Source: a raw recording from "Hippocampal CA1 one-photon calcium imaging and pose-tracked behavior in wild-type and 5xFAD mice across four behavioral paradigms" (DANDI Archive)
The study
A collection of 201 sessions from 47 mice, made for asking how CA1 cells represent place, movement, objects and context across days, genotypes (wild type, 5xFAD) and treatments (saline, NMDA-receptor blocker MK-801).

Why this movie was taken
One recording of many, not chosen for its content. A wild-type male, 11 months old, freely explores a round 98 cm arena on day 2 of 3; the clip starts 656 s into the session, about 14 min after MK-801 (0.3 mg/kg i.p.). Dorsal CA1 is filmed through a GRIN lens with a head-mounted one-photon miniscope; GCaMP6s brightens as calcium rises. Left: fluorescence, fixed contrast. Right: local dF/F above each pixel's 30th percentile, diffuse background subtracted, black 0 to white +23.4%; field-wide changes show only on the left. 178 frames, 0-59.43 s, each averaging 10 (about 0.34 s), so fast events blur; 2.47 µm pixels; motion-corrected, lossy video. The animal is not visible. Scored behaviour: motionless 14.2-16.1 s; rearing 0.0-0.9, 4.3-5.9, 12.2-12.9, 16.3-19.1, 50.6-51.4 s; middle zone 6.6-11.0 s, otherwise by the wall; 2-s mean speeds 0-16 cm/s, highest at 44-46 s.

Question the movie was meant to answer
Which places in the field change in brightness, when, and does this relate to the animal's movement, rearing or position?

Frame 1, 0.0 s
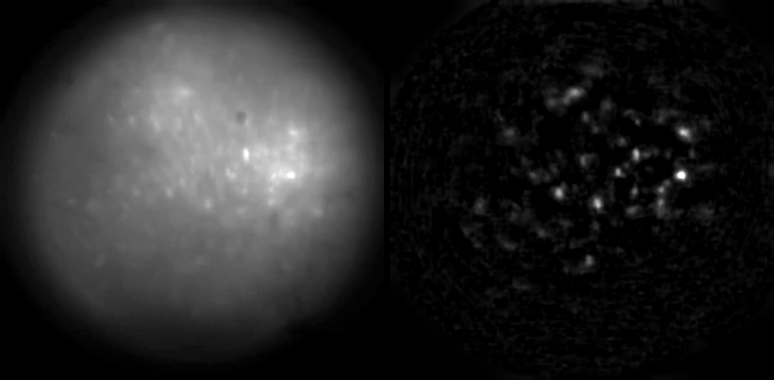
A sparse subset of dorsal CA1 neurons is active as the wild-type mouse rears by the wall. The labelled cells are probably mostly pyramidal neurons, driven by CA3 and entorhinal input and held in check by local interneurons, so only a few fire at once. Spikes, especially bursts, open voltage-gated calcium channels. GCaMP6s reports the calcium that enters and fades over seconds, so a bright cell may have fired well before this frame.

In other work, many CA1 cells fire at particular places, and running shifts the network into theta rhythm. MK-801, given about 14 min earlier, blocks NMDA receptors, which support plasticity and burst firing. It can also weaken interneuron drive, but in three mice a slightly lower dose reduced CA1 calcium fluorescence and raised cell-cell correlations [PMC11592077]. Without a saline session from this mouse, this clip cannot isolate that effect; it can test whether cells follow movement, rearing or position.

Now one soma-sized spot reaches the top of the dF/F scale, and about a dozen scattered cells are moderately raised. A second cell, nearly as bright in raw fluorescence, shows only modest dF/F, so much of its glow is probably baseline calcium or high indicator expression. The hazy patches are probably out-of-focus cells or neuropil. One frame cannot tie any cell to the rear.

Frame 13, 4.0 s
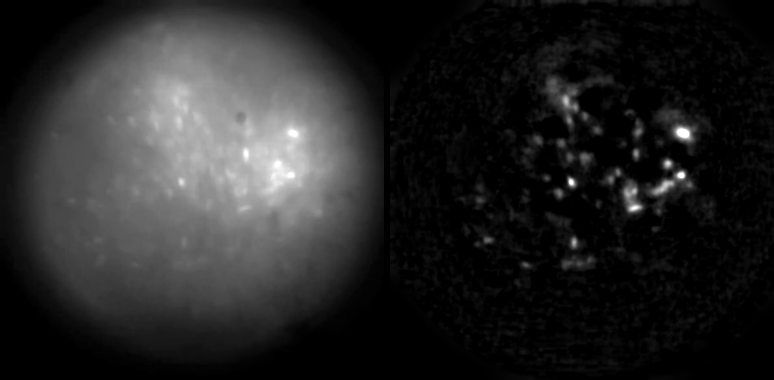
CA1 adds active cells between two rears while the mouse hardly travels (1-2 cm/s): the area of raised calcium more than doubles from 0.0 to 4.0 s. A mid-field neuron lights up during the first rear, not after it: it begins at 0.3 s, is saturated by 0.7 s and peaks near 1.3-1.7 s, then falls by about a third by 4.0 s. This is the fast rise and slow decay expected when a burst lets calcium in and pumps and buffers clear it. From about 2 s a neuron that was only moderately raised climbs to saturation, and by 3.4-4.0 s a cluster of neighbouring cells joins it, along with a hazier patch that is probably deeper cells or neuropil.

This later group starts about two seconds before the rear scored at 4.3 s, so rearing itself cannot have triggered it. Heading, view or preparation to rear remain possible; at this speed a large change of place is unlikely. The initially brightest cell stays high throughout, which suggests repeated firing rather than one burst. Strong somatic transients clearly persist after MK-801, plausibly because AMPA-driven spikes still open voltage-gated calcium channels.

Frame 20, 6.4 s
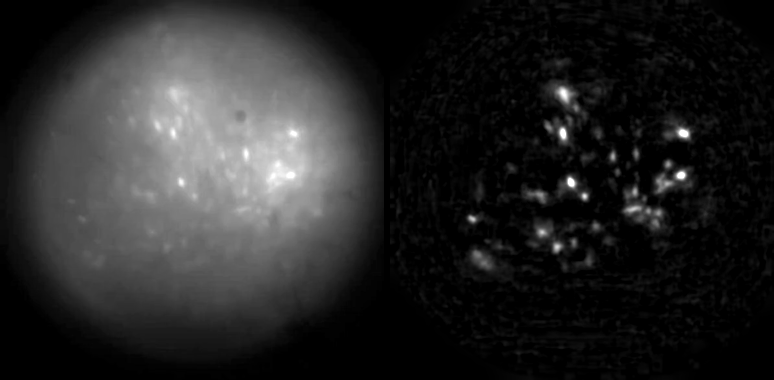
CA1 makes its broadest recruitment so far during the second rear (4.3-5.9 s). Between 4.4 and 5.4 s about 15 separate sites start to climb, as many as independent timing would yield only in its rarest second, so some shared drive is plausible. The mid-field neuron that fired in the first rear fires again, climbing from 4.7 s to a higher peak at 5.4 s, joined weakly by a close neighbour. Two cells farther toward the field edge reach high levels by 5.7-6.0 s, and hazier patches appear on the opposite side, probably out-of-focus cells or neuropil.

The mouse moves at only about 2 cm/s before the last moments, so posture, head orientation or view fit better than running. Several cells stay bright after the rear ends, which slow clearance could explain. One small spot jumps only at 6.4 s, just before the mouse enters the middle zone. The initially brightest cell looks constant because it is clipped: pixels on its flank, which are not, dip at 4.7 s and recover by 5.4 s, so it too probably bursts during this rear. The later rears can test which cells repeat.

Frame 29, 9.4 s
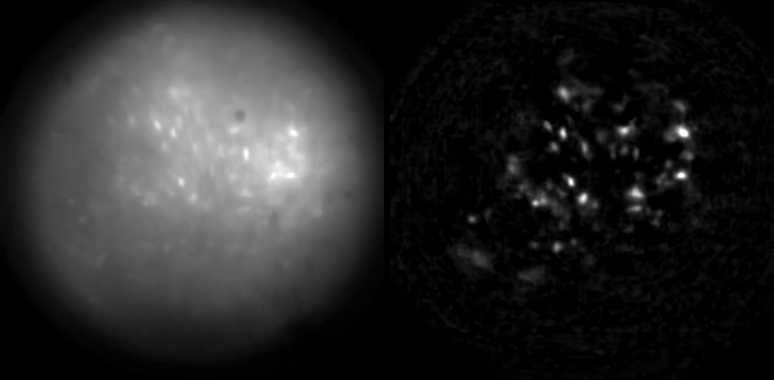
CA1 hands activity to another set of cells as the mouse speeds up to about 7 cm/s, leaves the wall and crosses the middle zone (from 6.6 s), while the total active area shrinks by over a third. No ensemble beyond chance switches on at entry, although one neuron leaps from baseline to near saturation across it (6.0-6.7 s). Others follow in turn: a neuron that is faint at 7.1 s is clear by 7.7-8.1 s and stays raised. A neighbour of the bright mid-field cell strengthens from 8.4 s and approaches it by 9.1-9.4 s, and a nearby group also rises. Within the older cluster, one cell brightens at 9.4 s while its neighbours fade. Such staggered recruitment is what place cells with different fields would produce along a path, but one pass cannot separate place from speed or heading.

Cells that rose around the second rear dim gradually and smoothly, losing half their signal in about 4-6 s, so slow clearance alone can keep them visible 3.5 s after the rear. Two cells on one side of the field still look saturated, but this hides change: their unclipped flanks are both falling by 9.4 s, so they are not indifferent to the crossing by this evidence.

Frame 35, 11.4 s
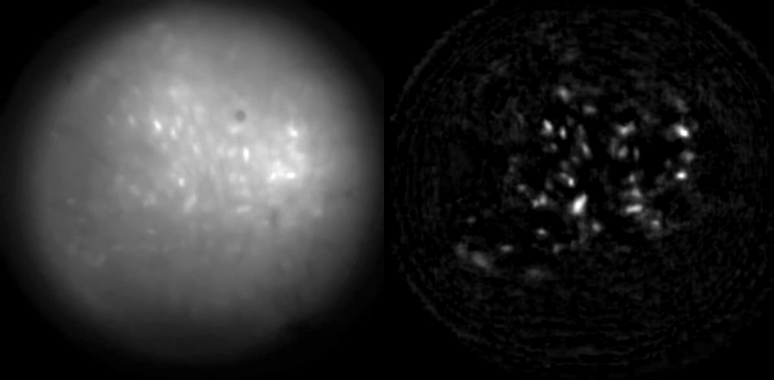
CA1 changes on two scales as the mouse reaches about 11 cm/s and finishes crossing the middle zone. Raw fluorescence climbs about 9% across the whole field, including parts with few resolved cells, from 9.4 to 11.4 s. Rising neuropil and out-of-focus activity with running could cause this, but blood flow, focus or light level could too; such broad background swings are typical of one-photon endoscopes [PMC5871355].

Within this glow, activity passes between immediate neighbours. The mid-field cell that peaked near 9.1 s dims until 10.1 s, and by 10.4 s an elongated profile lights up almost on top of it and stays bright to 11.4 s. The surrounding cells hold their places, so this is probably a second, partly overlapping neuron starting to burst. In a pair toward the opposite side, the neuron that leapt up at middle-zone entry fires again from 10.4 s and overtakes its fading partner.

Several of these rises begin before the scored return to the wall zone at 11.0 s, so crossing that boundary cannot have triggered them; location, speed or heading could. The two persistently bright cells look unchanged only through clipping: one has lost about half its flank signal since 8 s, and the other is declining steadily.

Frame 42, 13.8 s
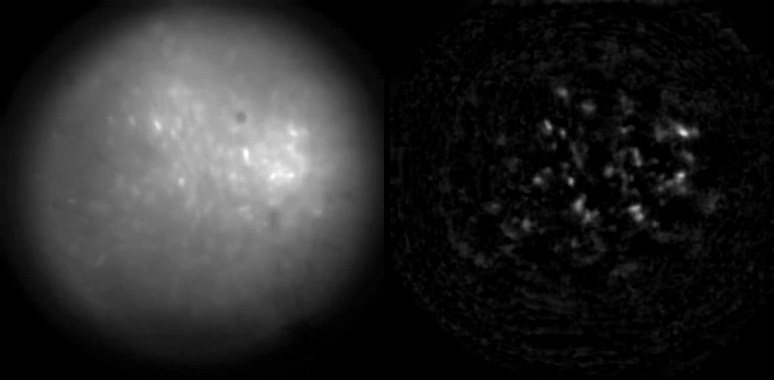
CA1 activity thins out around the third rear (12.2-12.9 s) instead of surging with it. Raw fluorescence across the whole field falls about 7% from 11.4 to 13.8 s, so the broad glow of the run is subsiding too. The elongated mid-field neuron dims steadily, as expected if bursting stops while calcium is cleared, and patches toward the field edge fade. Two modest rises run against this trend: a small neighbour beside that neuron and a close partner of another cell both become clear by 12.1 s, just before the scored rear, and persist after it. Rear onset therefore cannot have started them, though preparation for it could.

At 12.8 s many profiles soften or change outline together and the tissue shifts by roughly half a pixel, so a small focus or tissue shift during the rear may account for part of the dimming and for several faint new profiles. Even so, no strong new group appears, which weakens the idea of a general rear response. Both persistently bright cells are now waning; the one that looks steadier does so only because it began further above the top of the scale.

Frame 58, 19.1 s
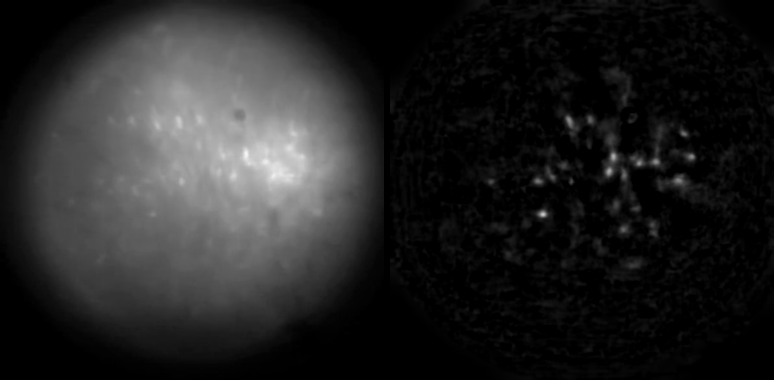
CA1 stays sparsely active while the mouse is motionless (14.2-16.1 s), then changes its active set during the long rear (16.3-19.1 s). During the pause most bright cells slowly fade, though a close pair becomes clear by 14.8 s, and raw fluorescence over the whole field sinks about 7% from 13.8 to 16.1 s, so the broad signal falls with movement. In other work, immobility favours sharp-wave ripples, but no synchronous flash stands out here, and such brief events could be blurred away.

During the rear, one cell near the bright cluster strengthens by 16.5 s, a band of mid-field cells follows by 17.5 s, and an elongated neuron peaks near 18.1 s. A separate soma brightens sharply only at 18.8-19.1 s, as others dim. These staggered rises fit different cells being recruited as posture or view changes, rather than one shared rear-onset drive. However, many outlines change together and a ring appears around the fixed dark spot at 19.1 s, so tissue or focus shift may contribute; the isolated late soma is the stronger candidate for real firing. The cell brightest at 13.8 s fades steadily from rest into the rear, consistent with reduced firing.

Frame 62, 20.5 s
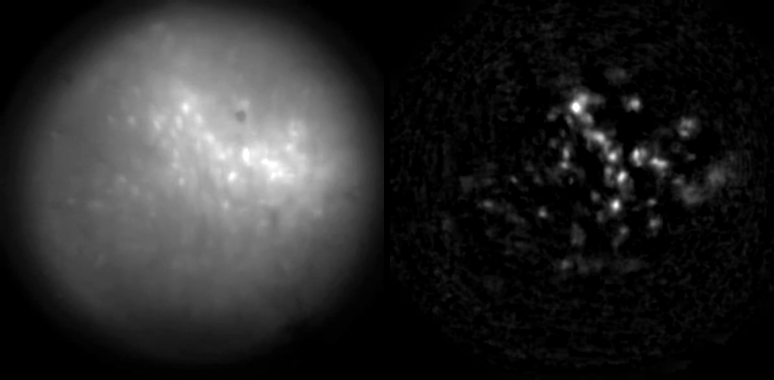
CA1 recruits an abrupt, concerted group just after the long rear ends (19.1 s), rivalling the burst of recruitment in the second rear. A cell below the mid-field band begins rising at 19.5 s and is bright by 19.8 s. A diagonal chain of neighbours follows by 20.1 s, and the neuron at its far end reaches saturation at 20.5 s. Further cells near the bright cluster and two outlying ones rise too. About 14 sites climb between 19.5 and 20.5 s and the active area triples, at the edge of what independent timing would give. Onsets spread over about a second suggest overlapping bursts, perhaps from shared input as the mouse comes down, rather than one brief synchronous discharge.

Raw fluorescence over the whole field also jumps about 9% between 19.8 and 20.5 s, although the mouse averages only 3 cm/s, so this broad signal does not need fast running. Part may be neuropil activity; part may be tissue settling, since profiles change and the ring around the dark spot disappears. The chain rises more than its surroundings, which supports real calcium entry there. The isolated soma from 19.1 s fades steadily, as after a short burst. The ends of the earlier rears brought no comparable surge, so landing alone is not a sufficient trigger.

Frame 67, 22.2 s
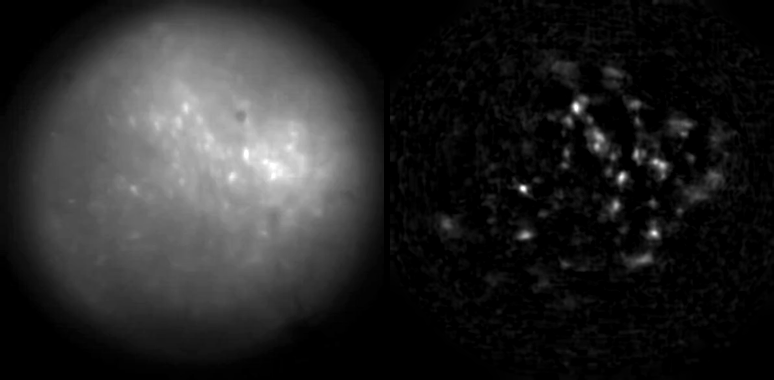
CA1 now replaces the concerted post-rear group with a scattered new set, while the mouse stays in the wall zone and is neither rearing nor motionless by the scoring. A cell below the mid-field chain and an elongated profile beside it strengthen at 21.2 s. Two well-separated cells across the field follow at 21.5 s, and one becomes a sharp, bright soma by 21.8 s. That soma also stands out in raw fluorescence while the chain stays in place, so real calcium entry is more likely than a tissue shift.

Much of the chain fades gradually, as does the cell that began the surge, consistent with bursting that has slowed or stopped while calcium is cleared. The neuron at the chain's far end stays bright, probably through continued firing. The new cells start about two seconds after the rear ended, so landing is an unlikely direct trigger; a changing position, heading or speed could recruit them instead.

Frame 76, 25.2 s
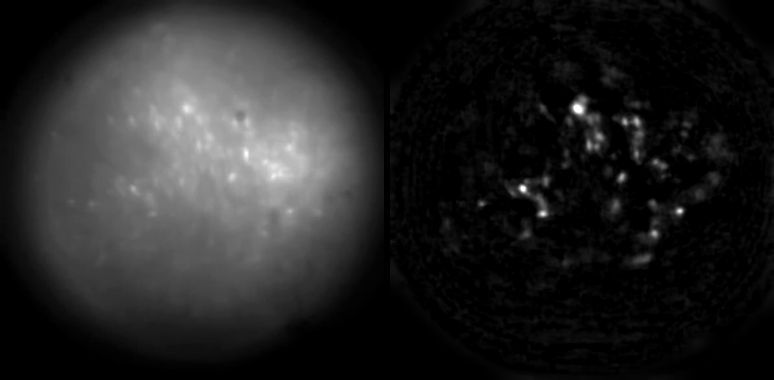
CA1 shifts its activity to a new scattered set while the mouse barely moves by the wall (about 1 cm/s), neither rearing nor motionless by the scoring, so a changing active set needs no scored transition and little change of place. Beside the soma that lit up at 21.5-21.8 s, a faint patch appears by 22.8 s. A second soma strengthens at 23.5 s and is bright by 24.2 s, with a curved glow linking the pair. This soma is the isolated one that fired at the end of the long rear, now bursting again without a rear. The link could be a process, but a row of blurred cells is equally plausible, because most CA1 pyramidal dendrites run roughly along the viewing axis here.

By 24.2 s an already bright neuron at one end of the mid-field band saturates, consistent with renewed bursting. A small distant soma also sharpens, and a row of cells near the dark spot strengthens through 24.8 s. Profiles sharpen together at 24.2 s, so focus may contribute, but the new somata also appear in raw fluorescence and persist. Meanwhile several earlier cells and hazy patches fade gradually, as calcium clearance outpaces new entry, and the whole-field glow drifts down while the mouse is slow.

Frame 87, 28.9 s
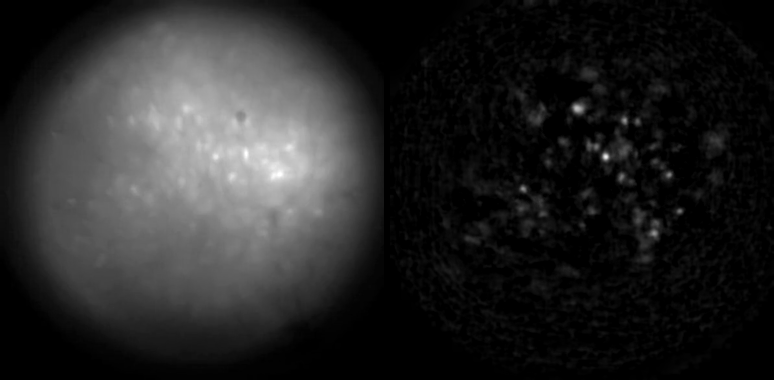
CA1's resolved cells and its diffuse signal move in opposite directions: the previous set drains away faster than new cells are recruited, yet raw fluorescence over the whole field climbs about 9% from 25.9 to 28.9 s as the mouse picks up from 1 to 3-4 cm/s. Cells outside the focal plane and neuropil could be gaining activity unseen, though blood flow, focus or light level could also lift the glow. The lull in resolved cells therefore needs no pause, and may not be a lull of the whole network.

The dominant neuron at the end of the mid-field band dims steadily but still stands out at 28.9 s, as expected from tapering spikes and slow calcium clearance. The paired somata also fade, but the later-recruited one and the curved link weaken first, by 25.9-26.5 s, while its partner stays bright until about 27.5 s. Their different time courses favour two separately firing cells.

Recruitment continues at low level: a small group beside the band rises modestly by 26.5 s, then fades. A soma below the band appears at 28.2 s and is bright by 28.9 s, standing out in raw fluorescence too, which supports real calcium entry. Position, heading or speed could drive this cell; rearing cannot, since none is scored here.

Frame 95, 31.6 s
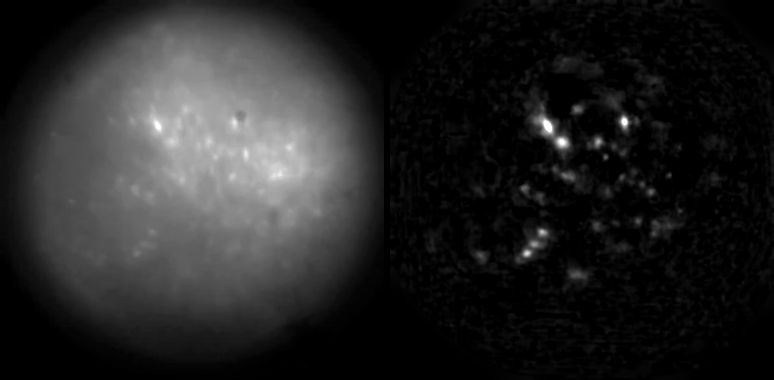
CA1 breaks out of the lull with another concerted recruitment, this time in a mouse neither rearing nor pausing by the scoring and moving slowly (about 2 cm/s). Until 30.2 s the older cells keep fading, including the soma that appeared at 28.2 s, while two weak somata emerge away from the main cluster by 29.9 s. A pair of neighbours is faint at 30.6 s, bright by 31.2 s and saturated by 31.6 s, and a soma beside the dark spot climbs with them. The brighter of the pair is the neuron that leapt up at middle-zone entry (6.4-6.7 s), so it fires by the wall as well. A third cell then fills in between the two early somata.

The neurons probably fire overlapping bursts, since calcium entry outruns clearance in several separated cells within about a second. They brighten while other cells hold their places and the whole-field glow slightly falls, so neither a focus shift nor a background change explains them. Shared input could align them, but about ten sites rising together is within chance for independent cells. The surge at 20.5 s therefore need not have depended on landing from a rear.

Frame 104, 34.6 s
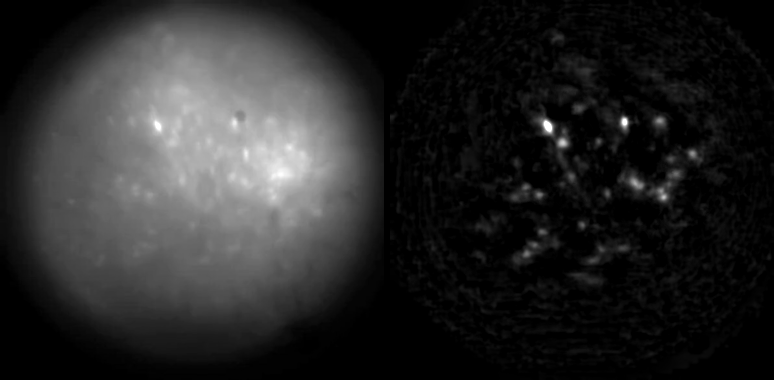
CA1 sustains part of the surge while recruitment passes to new groups elsewhere, with no scored rear or pause. Raw fluorescence over the whole field climbs about 7% from 31.6 to 33.6 s as the mouse speeds up from 2 to 7 cm/s, again linking the diffuse signal to movement. In the saturated pair, one neuron stays at the top of the scale but its neighbour dims by 34.2 s. The soma beside the dark spot also stays saturated, so it probably kept firing at least to 33 s. The row of three somata fades and blurs, as expected when clearance outpaces calcium entry.

A small group between that row and the pair rises by 32.2 s and weakens by 34.2 s, while a separate soma appears at 32.9 s, peaks near 33.2-33.6 s and then fades. At 34.2 s an arc of cells brightens around the bright cluster on the opposite side, with another patch joining at 34.6 s. These cells gain on their surroundings after the whole-field glow has levelled off, consistent with shared input to them, perhaps as position or speed changes. However, profiles elsewhere soften or streak together, so a tissue or focus shift could exaggerate this last rise.

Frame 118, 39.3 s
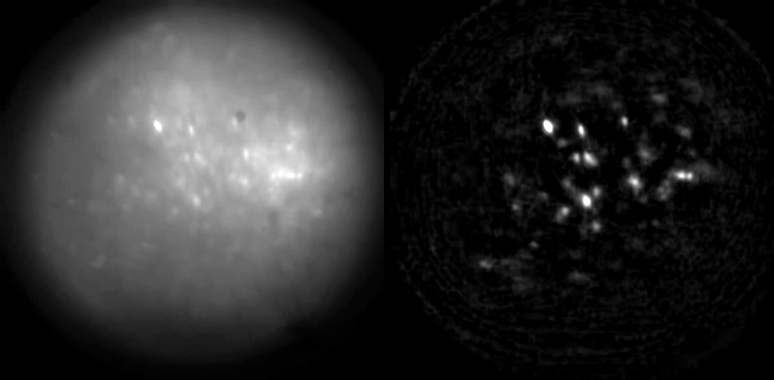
CA1 builds a third overlapping active group, again with no scored rear or pause. A mid-field soma goes from faint at 35.3 s to saturated by 36.3 s, while another lights up nearby and one in the bright cluster saturates. Recruitment then continues among close neighbours: a small partner becomes clear by 36.9-37.6 s, a second cluster cell separates by 37.6 s, and a slender profile beside the long-lasting neuron of the earlier pair is bright by 38.6 s. These staggered onsets favour separate bursts over one synchronous volley, although shared place or speed input could bias them all.

That long-lasting neuron has stayed saturated for nearly 8 s and even strengthens after 36.3 s, so it must keep firing; slow GCaMP6s decay alone would have dimmed it. The soma beside the dark spot fades steadily instead, so the two cells no longer share a drive. Part of the arc seen at 34.6 s persists as sharp somata, which supports real calcium entry there over focus shift.

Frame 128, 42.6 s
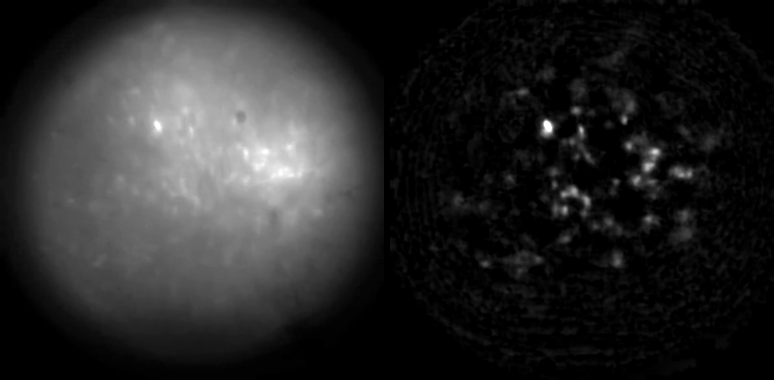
CA1 passes activity from the third group to two neighbouring ensembles, with no scored rear or pause, in a mouse already running at 9-13 cm/s. The speed peak comes later (44-46 s), so top speed cannot be the trigger, but running itself could be. Near the bright cluster, a hazy patch at 40.0 s grows into a chain of cells by 41.0 s and is strongest at about 41.6-42.0 s. It gains on its surroundings in raw fluorescence, supporting real calcium entry. Around the fading mid-field soma, other profiles fill in an arc by 41.6 s, probably separate overlapping neurons. Position, heading or speed could recruit both groups.

The central close pair, the slender neuron and the soma beside the dark spot dim gradually, as calcium clearance outpaces entry. The long-lasting neuron still looks saturated after about 11 s, but its unclipped flanks have fallen by about a quarter since 37.6 s, so it is waning, only more slowly than its neighbours; some continued firing is possible. By 42.6 s many profiles soften and broad patches appear, so a small focus shift may exaggerate the latest fading; out-of-focus cells or neuropil could also contribute to the haze.

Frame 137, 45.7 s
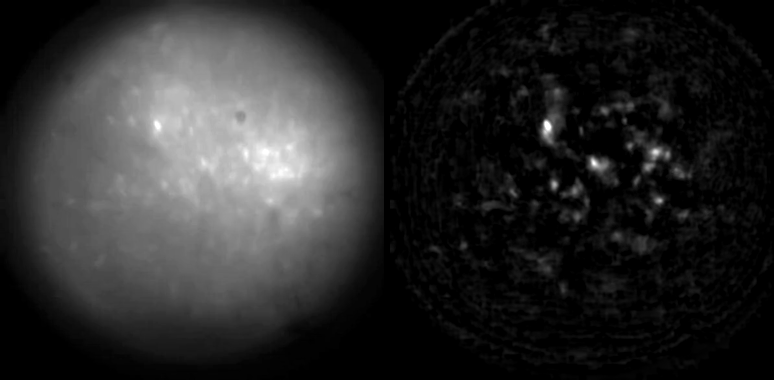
CA1 responds to the mouse's top speed (16 cm/s, 44-46 s) mainly through its diffuse signal. Raw fluorescence over the whole field climbs from 43.7 s and by 45.0-45.7 s is near its highest level so far, about 16% above its low during the slow spell near 25 s. Neuropil and out-of-focus cells driven by running could produce this, though blood flow, focus or light level are not excluded. The resolved cells do not surge as a whole; their active area stays nearly constant, so no single speed signal drives the in-focus population together.

Still, several cells start during this run. The clearest is a soma between the long-lasting neuron and the bright cluster: absent at 44.7 s, it emerges with surrounding haze at 45.0 s and is bright by 45.7 s, probably a fresh burst. A small soma beside the fading arc and one below the bright cluster also rise. They could follow a place crossed at speed or speed itself. A row of cells near the dark spot fills in by 44.3 s, then weakens, and one cluster neuron peaks around 44.7 s. The long-lasting neuron stays saturated in dF/F, but its bright core narrows and its flanks lose about a quarter of their signal from 43.7 to 45.7 s, so its calcium is falling through the fastest movement.

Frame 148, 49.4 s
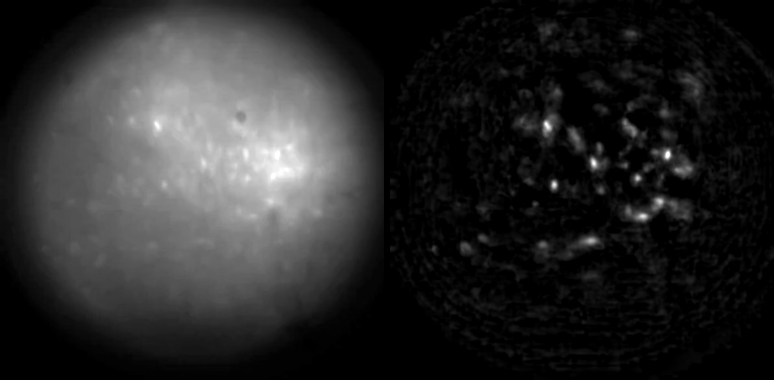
CA1 keeps its late-run cells active after the speed peak (44-46 s), then recruits a new group before the next rear. Its diffuse signal keeps following movement: raw fluorescence over the whole field peaks at 46.3 s, sinks about 6% as the mouse slows to 5 cm/s, and turns up again as it returns to 10 cm/s. The soma that appeared at 45.0 s fires again near 47.3-47.7 s, after the slowing, and gains a slender neighbour by 47.0 s, so top speed alone does not explain it. The small soma by the fading arc and another below the bright cluster saturate by 46.3 s and hold for about two seconds. Since transients here halve only over several seconds, bursts begun in the fast run plus slow clearance could nearly suffice for these two.

From 48.0 s a cell well away from the cluster strengthens, and by 49.4 s it belongs to a broken row of profiles, while a chain of cells grows beside the soma below the cluster. These rises start over a second before the rear at 50.6 s, so rear onset cannot trigger them; approach or preparation could. The long-lasting neuron still clips dF/F until about 49 s, but its flanks are already down to about half their 37.6 s peak, which favours tapering firing over a sudden stop.

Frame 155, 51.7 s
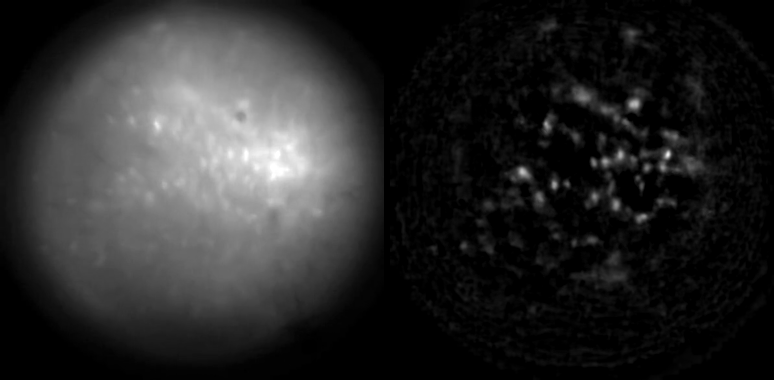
CA1 lets its pre-rear group fade through the short rear (50.6-51.4 s) and recruits a scattered new set as it ends. Raw fluorescence over the whole field drops about 8% from 50.0 to 51.0 s and regains most of it by 51.7 s, so the diffuse signal dips with the rear; a change of head posture or focus could contribute. The broken row away from the cluster peaks at about 49.7-50.0 s and is already dimming before the rear. The chain below the cluster weakens too, so neither group is sustained by rearing. The long-lasting neuron keeps dimming to 51.0 s, favouring tapering firing over a momentary focus change.

Recruitment is staggered. A small partner beside the soma near the fading arc appears by 49.7 s, and a neighbour of the late-run soma by 50.4 s, both before the rear. During it, a soma beside the dark spot and another toward the opposite side emerge faintly at 51.0 s and are bright by 51.7 s, when several more somata and a hazy band join. This resembles the surge after the long rear, perhaps reflecting shared input as the mouse comes down or changes view, though no more sites rise than chance would allow. The soma beside the dark spot gains on its surroundings, supporting real calcium entry, but small profiles sharpen together at 51.7 s, so focus may add to the rest.

